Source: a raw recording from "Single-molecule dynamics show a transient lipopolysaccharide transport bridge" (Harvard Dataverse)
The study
The authors follow single dye-labelled subunits of the lipopolysaccharide (LPS) transport machine (LptA, B, C, D or E) in bacteria, inferred to be live Escherichia coli. These proteins carry LPS from the inner to the outer membrane.

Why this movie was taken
It is one of many fast recordings, made for each subunit to track its motion. Here the subunit is LptE, the outer-membrane lipoprotein. Cells are listed as untreated; the file name adds 20 µM IPTG (probably to induce expression) and a JF dye, but tag and exact dye are not stated. Yellow to white: labelled LptE, by TIRF (only the cell side next to the coverslip is lit). Blue: cell bodies from one inverted phase-contrast still taken about 19 s earlier and repeated in every frame; it cannot show change and may be slightly offset. No stimulus is recorded. 150 frames, 0.10 s apart, 0 to 15.2 s, the start of a 51 s recording; a spot-rich 30.7 µm square, 0.080 µm per pixel. Smoothed, static background subtracted, fixed contrast, no bleach or drift correction. Spots are diffraction-limited, may bleach, blink or leave the lit zone, and some may be dye on the glass. It may be uneventful.

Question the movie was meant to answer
Where are the labelled LptE spots, and how, if at all, do they move over time?

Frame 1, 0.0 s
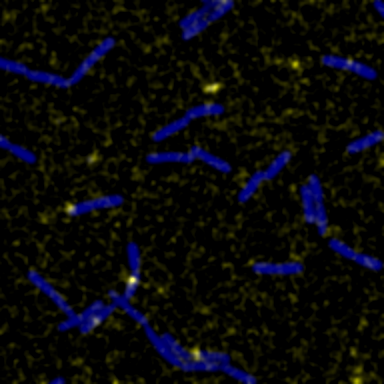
These rod-shaped bacteria, probably E. coli, must keep the outer leaflet of their outer membrane supplied with lipopolysaccharide (LPS). Other work shows that the ATP-driven LptB2FG complex extracts LPS from the inner membrane and pushes it along a periplasmic bridge of LptC, LptA and LptD domains. LptD's barrel then inserts it into the cell surface. LptE, a lipoprotein anchored in the outer membrane, sits as a plug inside that barrel and helps it fold. LptE's motion could therefore report its state: a subunit locked into a translocon, and perhaps a bridge, should be nearly immobile in the crowded outer membrane, whereas an unpartnered lipoprotein might wander more freely.

At the start, only a few cells carry a distinct LptE signal, consistent with sparse labelling or with few molecules in the lit zone. One candidate lies at the pole of a lone rod, a bright one on a short cell in the branched cluster, others in crowded cells below, and a faint one near the middle of an isolated rod. Several equally clear spots lie off any cell, probably dye on the glass, so spots on cells are not automatically LptE. Many cells are joined end to end, suggesting recent or ongoing division. Mobility cannot be judged from one frame.

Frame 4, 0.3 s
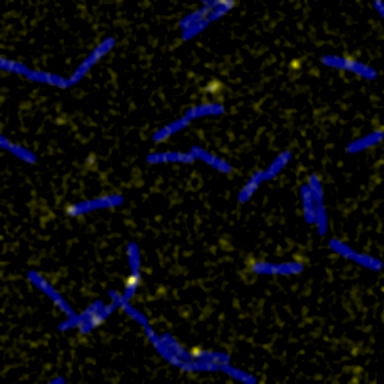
The clearest LptE candidates hold their places over these 0.3 s. The signals on the short cell of the branched cluster, at the pole of the lone rod and in the crowded cells below each stay within about 0.2 µm, roughly the precision expected by eye here. A protein diffusing at 0.1 µm²/s, typical of many inner-membrane proteins, would spread by about 0.35 µm in this time. Fast wandering therefore looks unlikely for these molecules, but a slow, unpartnered outer-membrane lipoprotein could also seem still over so short a time, so this does not yet show that LptE is locked into LptD.

The off-cell spots are just as stationary, so immobility alone cannot separate translocon-bound LptE from stuck dye. The polar signal looks dimmer, but its change is within frame-to-frame flicker, and no clear loss or arrival is established. Longer tracks are needed to tell slow diffusion from confinement.

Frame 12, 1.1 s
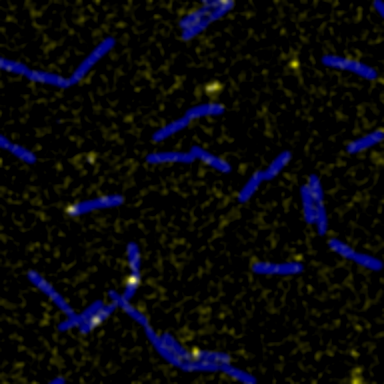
The brightest LptE candidates remain tethered. The signals on the short branched-cluster cell, at the lone rod's pole and among the crowded cells below each scatter by only about 0.03 to 0.08 µm around a fixed centre, which is little more than localisation error. In 1.1 s, free diffusion at 0.1 µm²/s would spread a molecule by about 0.7 µm, and at 0.01 µm²/s by about 0.2 µm. Both are now unlikely for these spots, although still slower diffusion remains possible.

LptE seated in LptD would fit, but so would crowding by neighbouring barrel proteins: in other work, the outer-membrane receptors BtuB and Cir were confined to domains of about 0.5 µm (PMC5147803), and older outer-membrane proteins are segregated toward the poles (PMC9242858). The polar signal is bright again, so its earlier dimming was flicker. The faint mid-rod candidate is indistinct now, too weak to call a loss.

An off-cell site about 3 µm from the nearest rod flashes at 0.4 s and fades in place. Other off-cell spots are equally still, so stuck dye remains an alternative.

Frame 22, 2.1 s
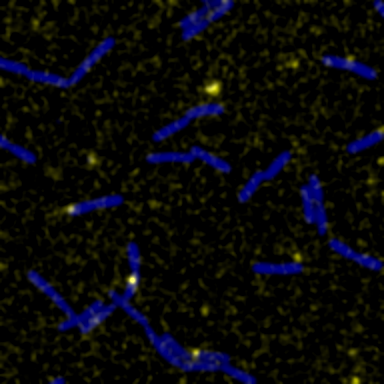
The LptE candidates still hold their places, so confinement is now more likely than slow wandering. The signals on the short branched-cluster cell, at the lone rod's pole and in the crowded chain at the cluster's lower end scatter by no more than about 0.08 µm after 2.1 s. Free diffusion at 0.01 µm²/s would typically spread a molecule by about 0.3 µm by now and should have been seen; only diffusion of roughly 0.001 µm²/s or less still fits.

A second candidate in the crowded cells, on the branched cluster's other arm, stays in place through 2.0 s and dims in the last frame. Its signal has varied this much around a steady level throughout, so a single dim frame is not a loss, and nothing shows it moving away. LptE held in LptD's barrel would explain the stillness, as would membrane crowding.

A signal just outside one end of an isolated rod, weakly present since the first second, is at its brightest at 1.7 s. It lies about 0.5 µm off the outline, so it could be LptE only if the outline is shifted. Off-cell spots also stay fixed while flickering, so stuck dye remains possible.

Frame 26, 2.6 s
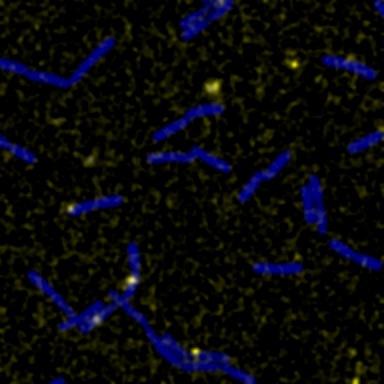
The LptE candidate on the branched cluster's other arm keeps its site: its signal is strong again at 2.2 s and present at 2.6 s, within about 0.1 µm of its earlier place. The dim frame at 2.1 s lies within this weak spot's frame-to-frame variation, so neither bleaching nor a distinct blink need be invoked. The other three steady candidates also hold their positions, so four molecules or small groups now look confined or extremely slow. That fits LptE plugged into LptD, but cannot distinguish it from trapping among neighbouring outer-membrane proteins.

The bright off-cell object beside a chained pair of cells stays fixed but changes outline from frame to frame. It is broader than the spot on the short cell and coincides with a dense speck in the earlier phase still, so it is probably several dyes on an aggregate or debris, and is a poor reference for single-molecule motion. No candidate visibly travels along a cell.

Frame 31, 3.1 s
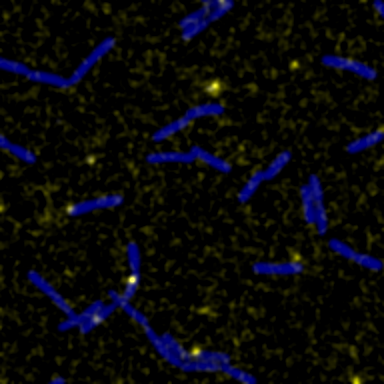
Four LptE candidates stay anchored: those on the short branched-cluster cell, on that cluster's other arm, in the crowded chain and at the lone rod's pole remain within about 0.1 µm of their earlier places at 3.1 s. Free diffusion at 0.01 µm²/s would typically spread a molecule by about 0.35 µm by now and is excluded for these spots; even 0.001 µm²/s is hard to reconcile with so little scatter.

The signal beside one end of an isolated rod, seen there since the first second, brightens again at 2.7 s and holds its place until 3.1 s. It lies roughly 0.5 µm outside the cell outline, so LptE in that envelope would require a shifted outline; blinking dye on the glass is at least as likely. No track leads to it, so its brightening does not show LptE moving.

The faint mid-rod candidate on another isolated cell shows most clearly at 3.0 s, at the same site as before, consistent with a weak, steady emitter fluctuating near the noise limit rather than travel.

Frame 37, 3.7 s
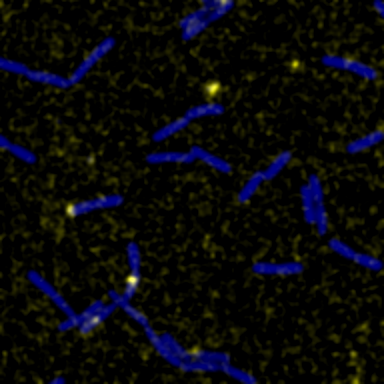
The LptE candidate on the branched cluster's other arm nearly doubles its signal at 3.4 s without moving. It stays bright through 3.6 s and dips for one frame at 3.7 s, always within about 0.15 µm of its site. A dye that had been dark at this site, or a second labelled LptE arriving from outside the lit zone, could explain the rise; no track leads to it along the cell, which favours the first.

The candidates on the short cell, at the lone rod's pole and in the crowded chain keep their places. The polar signal brightens as the crowded-chain one dims at 3.7 s; both changes are within ordinary flicker, and no track links them.

The signal beside the isolated rod's end weakens at 3.2 s and continues faintly in place to 3.7 s. Nothing appears along that rod, so dye flicker fits better than LptE moving into the cell. A bright off-cell spot also nearly vanishes around 3.3 s and returns in place by 3.6 s, so reappearance at one site cannot by itself identify LptE bound to LptD.

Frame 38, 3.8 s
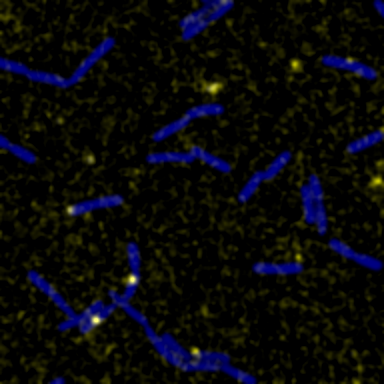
The LptE candidate on the branched cluster's other arm is bright again at 3.8 s at its usual site, so its dip at 3.7 s was momentary and the higher level that began at 3.4 s continues. The crowded-chain signal is back at its usual level while the polar one dims. Because these changes occur without any track between the sites, they probably reflect dye or background fluctuation rather than LptE moving between cells. The short-cell signal is unchanged in position, and confinement or extremely slow diffusion remains the best description of all four.

The weak signal beside one end of an isolated rod strengthens at the site it has occupied since the first second, about 0.5 µm outside the outline, which fits blinking dye on the glass. A brighter signal also appears roughly 3 µm from the nearest rod; it is too far from any cell to be LptE in an envelope. The same site flashed at 0.4 s, so an object already stuck there has probably brightened.

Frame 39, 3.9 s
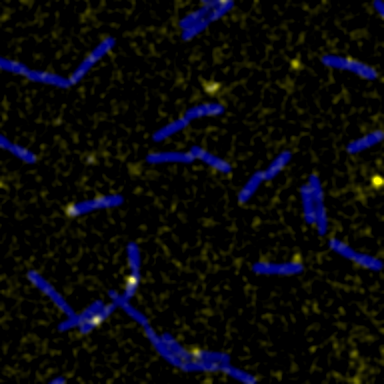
The LptE candidates show no resolved movement in this 0.1 s step. Those on the short cell and the other arm of the branched cluster, in the crowded chain and at the lone rod's pole all stay in place within localisation error. The short interval adds little to the case for confinement over very slow diffusion.

The clearest change is away from the cells. The signal roughly 3 µm from the nearest rod brightens sharply in place and is now the strongest in the field. Because the same spot flashed briefly at 0.4 s, a dye or labelled fragment already stuck there has probably switched on, although a new arrival at the same place cannot be excluded. Abrupt brightening followed by stillness therefore need not mean LptE joining LptD.

The weak signal beside the isolated rod's end persists at its long-held site. It remains about 0.5 µm outside the outline, and its slight shift is within localisation error, so blinking dye on the glass still fits best.

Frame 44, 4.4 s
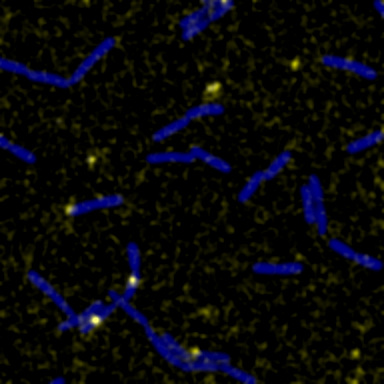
The four LptE candidates remain tethered. The signals on the short cell, on the other arm of the branched cluster, in the crowded chain and at the lone rod's pole scatter by only about 0.04 to 0.07 µm, and the other-arm signal holds the raised level it reached at 3.4 s. By 4.4 s, free diffusion at 0.01 µm²/s would typically carry a molecule about 0.4 µm, and at 0.001 µm²/s about 0.13 µm; neither fits, so four still spots favour confinement, or diffusion below about 0.0005 µm²/s. LptE plugged into LptD and tight trapping among outer-membrane barrels would still look alike.

The bright object far from any cell stays in place, declines through 4.1 and 4.2 s and is near background by 4.3 s. Since its site had already flashed at 0.4 s, this is probably a blinking object stuck to the glass rather than a visitor that landed and left. The candidates on cells persist far longer, but so do other off-cell spots, so persistence alone does not identify LptE.

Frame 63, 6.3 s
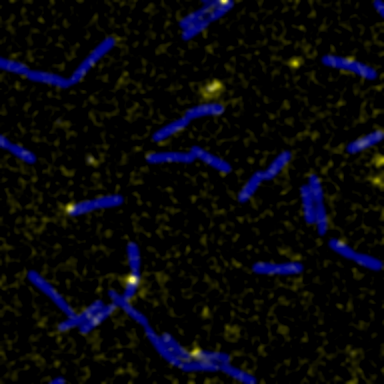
The LptE candidate on the branched cluster's other arm loses more than half its signal without travelling. It is still bright in place at 5.7 s, weakens from 5.8 s and by 6.0 to 6.3 s leaves only a faint, compact remnant at the same site. The raised phase that began at 3.4 s has therefore lasted about 2.4 s and ended in place. An extra dye that lit and then bleached or went dark would fit, beside another that remains; nothing comparable appears farther along the cell, so LptE leaving LptD is not supported.

The candidates on the short cell, at the lone rod's pole and in the crowded chain stay put with scatter below 0.1 µm. By 6.3 s, diffusion at 0.001 µm²/s would typically spread a molecule by about 0.16 µm, so confinement gains support.

The signal beside the isolated rod's end fades to a trace after 4.6 s. The site of the bright object far from any cell glows weakly again by 4.5 s and at 6.3 s, so that object never left the glass. LptD binding, membrane crowding and stuck dye all remain possible.

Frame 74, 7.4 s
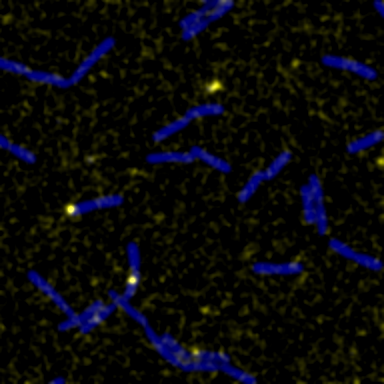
A second emitter probably lights up beside the polar LptE candidate. The signal at the lone rod's pole, dim at 6.5 to 6.6 s, jumps within one frame at 6.7 s to about twice its usual level and stays there through 7.4 s. Its centre shifts by only about 0.05 µm. That fits an additional dye roughly 0.1 µm away switching on. No track along the rod precedes the jump, so a labelled LptE sliding in is less likely, though entry from the unlit side of the pole cannot be excluded; a small tilt of the pole would be expected to change the signal less abruptly.

The short-cell and crowded-chain candidates hold their places and fluctuate around steady levels. On the branched cluster's other arm, the faint remnant persists at the old site.

A new, weak signal appears at 6.7 s about 0.4 µm outside the end of the isolated rod, on the other side from the earlier one, and stays through 7.4 s. Dye on the glass is likeliest, given its distance from the outline.

By 7.4 s, diffusion at 0.002 µm²/s would typically spread a molecule by about 0.24 µm. The measured scatter, below 0.1 µm, excludes this.

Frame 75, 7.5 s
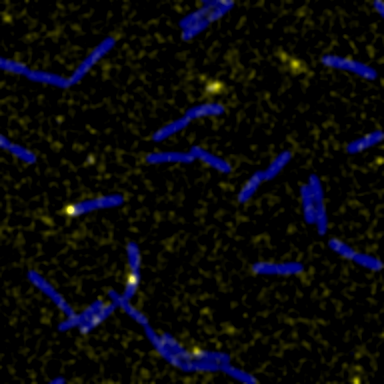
The LptE candidates show no resolved movement in this 0.1 s step. Those at the lone rod's pole, on the short branched-cluster cell and in the crowded chain stay in place, and the polar signal keeps the doubled level it reached at 6.7 s. So short a step cannot separate LptD-bound LptE from slow diffusion or membrane trapping. The branched cluster's other arm again shows only its faint remnant.

The main change is outside the cells. The signal about 2 µm from the end of the nearest rod, lit in place since the start, recovers from a dim frame, with a fainter patch roughly 1 µm beside it. That is too far away for LptE in this rod's envelope. Its long stillness points to dye or a labelled fragment stuck to the glass, and the patch may be a second dye or noise. Another off-cell signal brightens near the field's edge while one dims, which fits ordinary dye flicker.

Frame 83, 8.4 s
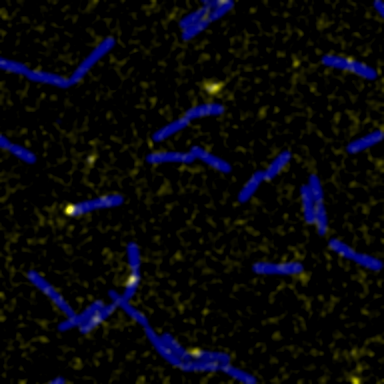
The LptE candidate on the branched cluster's other arm gains strength at its old site from about 7.9 s, clearest at 8.1 to 8.3 s. Its faint remnant had stayed there since 6.0 s, so this is a held dye brightening, or a second labelled molecule beside it, rather than a lost molecule coming back.

The polar candidate keeps its doubled signal through 8.4 s, now 1.7 s after the jump. It, the short-cell candidate and the crowded-chain one stay in place. The short-cell signal dims at 8.4 s without a track leading away, which fits dye fluctuation better than LptE escaping. LptD-bound LptE and tight crowding remain indistinguishable.

The off-cell signal about 2 µm from a rod's end, steady since the start, drops to about half within one or two frames around 8.3 s. Such a step suggests one of two dyes bleaching or going dark, and shows what losing one dye looks like in this recording.

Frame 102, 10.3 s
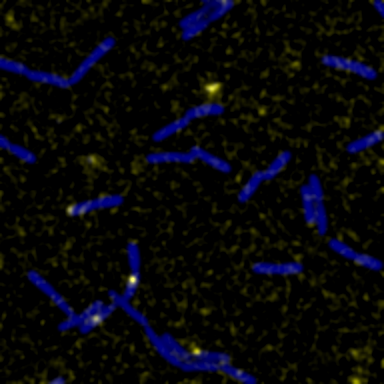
The extra emitter at the polar LptE site goes out: the signal halves in a single step between 8.4 and 8.5 s, back to the level it had before 6.7 s, and stays near that level in place through 10.3 s. The raised phase thus lasted about 1.7 s, with one-frame edges at both ends. That fits one added dye switching on and then bleaching or going dark beside a dye, or small group, that was there all along. No comparable signal moves along the rod, so LptE leaving LptD is not supported. A faint patch about 1 µm along the rod at 10.3 s is too weak to call movement.

The signal on the branched cluster's other arm is present throughout, at about the level it had in the first 3 s. The short-cell and crowded-chain candidates also stay put. At 0.002 µm²/s, typical spread would now be about 0.29 µm, yet displacements barely exceed localisation error, so free diffusion must be slower than about 0.0002 µm²/s if it occurs at all. The cause of the confinement remains open.

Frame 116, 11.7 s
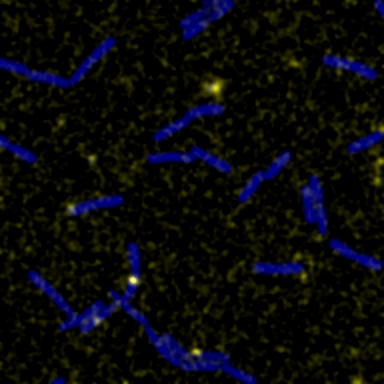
The extra emitter at the polar LptE site had not gone for good: the signal jumps at 10.5 s close to its earlier doubled level, remains raised at 10.6 s and settles back by 10.7 s. It then holds its ordinary level, with small fluctuations, to 11.7 s, all within about 0.2 µm. A second dye that blinks beside a steadier one explains this better than permanent bleaching, and needs no LptE arriving or leaving.

The short-cell candidate dims for one frame at 10.5 s and the crowded-chain one at 10.8 s, each recovering in the next frame. The signal on the branched cluster's other arm persists. All four sites hold: 0.002 µm²/s would typically spread a molecule by about 0.31 µm by now, far more than seen. LptD binding, tight crowding and stuck dye still look alike.

Near the field's edge, about 2 to 3 µm from the nearest rod, two off-cell sites about 1.5 µm apart flicker, one brightening around 10.8 s and the other at 11.0 s. Both sites have lit before and both are lit by 11.5 s, so this is probably two blinking dyes rather than one moving molecule.

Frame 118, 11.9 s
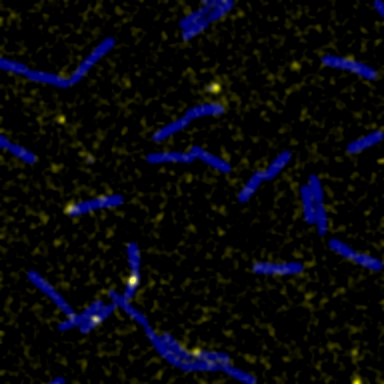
LptE still shows no resolved travel over this 0.2 s. The candidates on the short branched-cluster cell, at the lone rod's pole and in the crowded chain stay in place. The signal on the branched cluster's other arm strengthens in place by 11.9 s, with no track leading to it; the change is within its usual variation, so no new LptE need have arrived. The interval is too short to tell LptD-bound LptE from crowding in the outer membrane.

Beside the isolated rod's end, the weak signal present since 6.7 s fades sharply by 11.9 s without moving, as expected of a dye going dark on the glass.

The paired signals near the field's edge decline unevenly. The upper one weakens first, leaving the lower faintly visible at 11.8 s. By 11.9 s the lower is gone and a weak trace is back at about the upper site. That fits two independently blinking dyes, as suggested earlier. Other off-cell spots also brighten or fade in place, so the same flicker on cells cannot be read as LptE joining or leaving a translocon.

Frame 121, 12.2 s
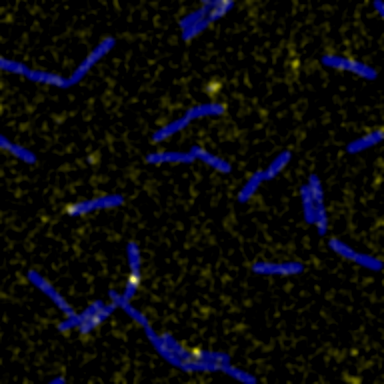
LptE again shows flicker without resolved travel. The candidates on the short branched-cluster cell, at the lone rod's pole and in the crowded chain stay in place. The polar signal peaks for one frame at 12.0 s and then weakens. A faint mid-rod patch on the same cell, at a site that has glowed weakly on and off since the start, disappears as the pole brightens, but covering the roughly 2.6 µm between them in 0.1 s would take diffusion above 10 µm²/s, implausible for a membrane lipoprotein. Dye or background fluctuation is likelier than LptE moving to the pole.

On the branched cluster's other arm, the signal is still at its usual level at 12.1 s and dims at 12.2 s, with no track leading away; one dim frame is within its normal variation and is not LptE leaving LptD.

The weak signal beside the isolated rod's end is gone by 12.1 s, ending in place after about 5 s. Another off-cell spot dims, recovers and fades in place over the same 0.3 s, so such changes need no change in LPS-transport assembly. LptD binding, crowding and stuck dye remain unresolved.

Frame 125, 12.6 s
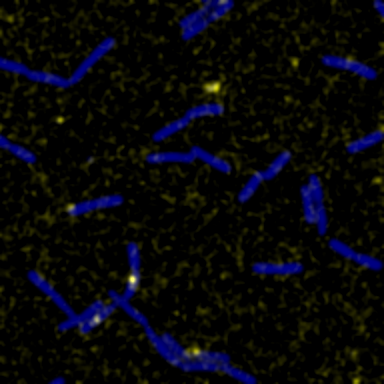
The LptE candidate on the branched cluster's other arm is back at its usual strength at 12.3 s and stays at the same site through 12.6 s, dimming for one frame at 12.5 s. No track leads to it. Its signal varies from frame to frame around a steady level within about 0.1 µm, as expected of a weak molecule, or small group, held in place; distinct on and off states are not resolved here.

The polar candidate is brightest at 12.3 to 12.4 s, then fades in place. Its centre seems to shift by 0.1 to 0.2 µm, which is within localisation error and is not evidence of LptE rounding the pole. The crowded-chain signal is slightly weaker at 12.6 s, while the short-cell one stays bright and fixed.

Off the cells, one site near the field's edge flashes at 12.4 s and another, about 2.5 µm from the nearest rod, brightens by 12.5 to 12.6 s. Similar flicker there means that stuck dye still cannot be ruled out, and LptD binding and crowding remain indistinguishable.

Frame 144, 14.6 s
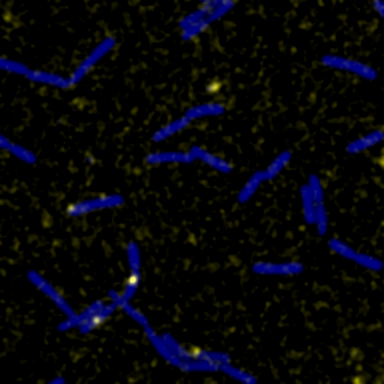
The LptE candidates remain anchored through 14.6 s. Those on the short cell and the other arm of the branched cluster, in the crowded chain and at the lone rod's pole scatter by only about 0.05 to 0.08 µm, and most of that is localisation error plus a slow drift shared with debris on the glass. Diffusion at 0.002 µm²/s would typically spread a molecule by about 0.34 µm by now, and 0.0005 µm²/s by about 0.17 µm; neither fits, so four still sites favour confinement, or free diffusion below about 0.0002 µm²/s.

The polar signal is strong at 13.0 to 13.3 s, weakens to 14.3 s and partly recovers by 14.6 s. The other-arm signal dims at 13.3 s and is bright again at 14.6 s. Both recover in place, so dye flicker fits better than LptE exchange.

Off the cells, the spot about 2 µm from a rod's end that halved around 8.3 s disappears at 14.1 to 14.2 s, completing what looks like the two-step bleaching of two dyes. About 3 µm from the lone rod, a site brightens from 13.0 s, peaks around 14.0 to 14.3 s and is much dimmer by 14.6 s; it coincides with a tiny speck in the earlier phase still, so it is probably dye on stuck debris.

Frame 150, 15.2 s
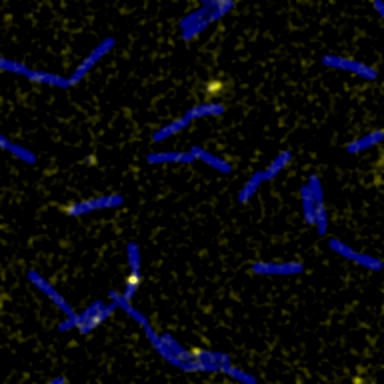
LptE ends this excerpt without visible travel. The candidates on the short cell and the other arm of the branched cluster, in the crowded chain and at the lone rod's pole all remain within about 0.1 µm of their original sites after 15.2 s. The other-arm signal dims at 14.8 s and recovers in place by 15.0 s. The polar signal stays weak, and its slight outward smear at 15.2 s is within localisation error for so dim a spot.

Off the cells, the speck that had dimmed at 14.6 s glows again at 15.1 to 15.2 s, which fits blinking dye on debris. A weak patch about 2 µm beyond the lone rod's pole is gone by 14.9 s without any matching gain at the pole.

The four sites therefore favour confinement, or free diffusion below about 0.0002 µm²/s. That is tighter than the roughly 0.5 µm domains reported for the outer-membrane receptors BtuB and Cir (PMC5147803), so ordinary crowding would have to be unusually strict here. LptE plugged into LptD would explain this, but so would stuck dye; comparing the motion of the other Lpt subunits could help separate these.

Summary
LPS made inside these bacteria must reach the outer leaflet of the outer membrane. In other work, LptB2FG powers its extraction, LptC, LptA and LptD form the bridge, and LptE plugs LptD's barrel at the exit (PMC3944529). LptE seated there should barely move.

Four LptE candidates stayed at their sites from 0 to 15.2 s, with scatter of only about 0.05 to 0.08 µm: on the short branched-cluster cell, on that cluster's other arm, in the crowded chain and at a lone rod's pole. Their brightness changed far more than their position. The other-arm signal nearly doubled at 3.4 s, fell from 5.8 s to a faint remnant and later regained its first level. The polar signal doubled in one frame at 6.7 s, halved in one step at 8.5 s and flashed again at 10.5 to 10.6 s. Neither was ever clearly lost, and no track linked any sites. Off-cell signals behaved alike: one faded in two steps, around 8.3 s and 14.1 s, and one 3 µm from any rod flashed at 0.4 s, peaked from 3.8 to 4.2 s and relit later. No response to a stimulus, LPS transport or bridge assembly was seen directly.

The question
The movie answers this partly. The clearest LptE candidates sit at a pole, near a cell junction and among crowded cells, while most cells show no distinct spot. They do not travel: over 15.2 s free diffusion above about 0.0002 µm²/s is excluded, and what little shift remains is mostly a drift shared with debris on the glass. Motion would have been visible, because in a recording of the inner-membrane ATPase subunit LptB at the same frame rate many spots wander by 0.2 to 0.6 µm; in a second LptE recording most long-lasting spots are still and a few shift by up to about 0.5 µm. Equally still off-cell spots, several on specks visible in the phase still, mean that LptD binding, tight membrane trapping and stuck dye cannot be separated here, and four spots cannot represent all LptE.

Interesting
1. Two LptE candidates lie at cell ends: one at the lone rod's pole, another near the junction of the short cell and its neighbour. In other work LptD is found at poles although new LPS is inserted along the cylinder and at division sites, not at old poles (PMC11898776). A polar LptE could therefore sit in a translocon without a bridge. Confidence is low with two spots and an imperfect overlay. Two-colour imaging of LptE with LptC or LptA, by pole age, would test this.

2. The polar and other-arm signals roughly double for about 1.7 and 2.4 s, then fall, without moving. A second dye held close beside the first, switching on and off, would fit; at the pole the centre shifts by about 0.05 µm, as expected if two emitters lie roughly 0.1 µm apart. LptE entering from the unlit side of the cell is possible but less likely. Confidence is moderate for a second emitter, low for a translocon cluster. Bleaching-step counts and two-colour imaging with LptD would help.

3. The still spots scatter less than the roughly 0.5 µm domains reported for the outer-membrane receptors BtuB and Cir (PMC5147803). LptE may be held by something stiffer than crowding, such as a bridge to the inner membrane. Confidence is low while stuck dye is not excluded. Tracking LptE after blocking bridge assembly, with a dye-only control, would separate these.

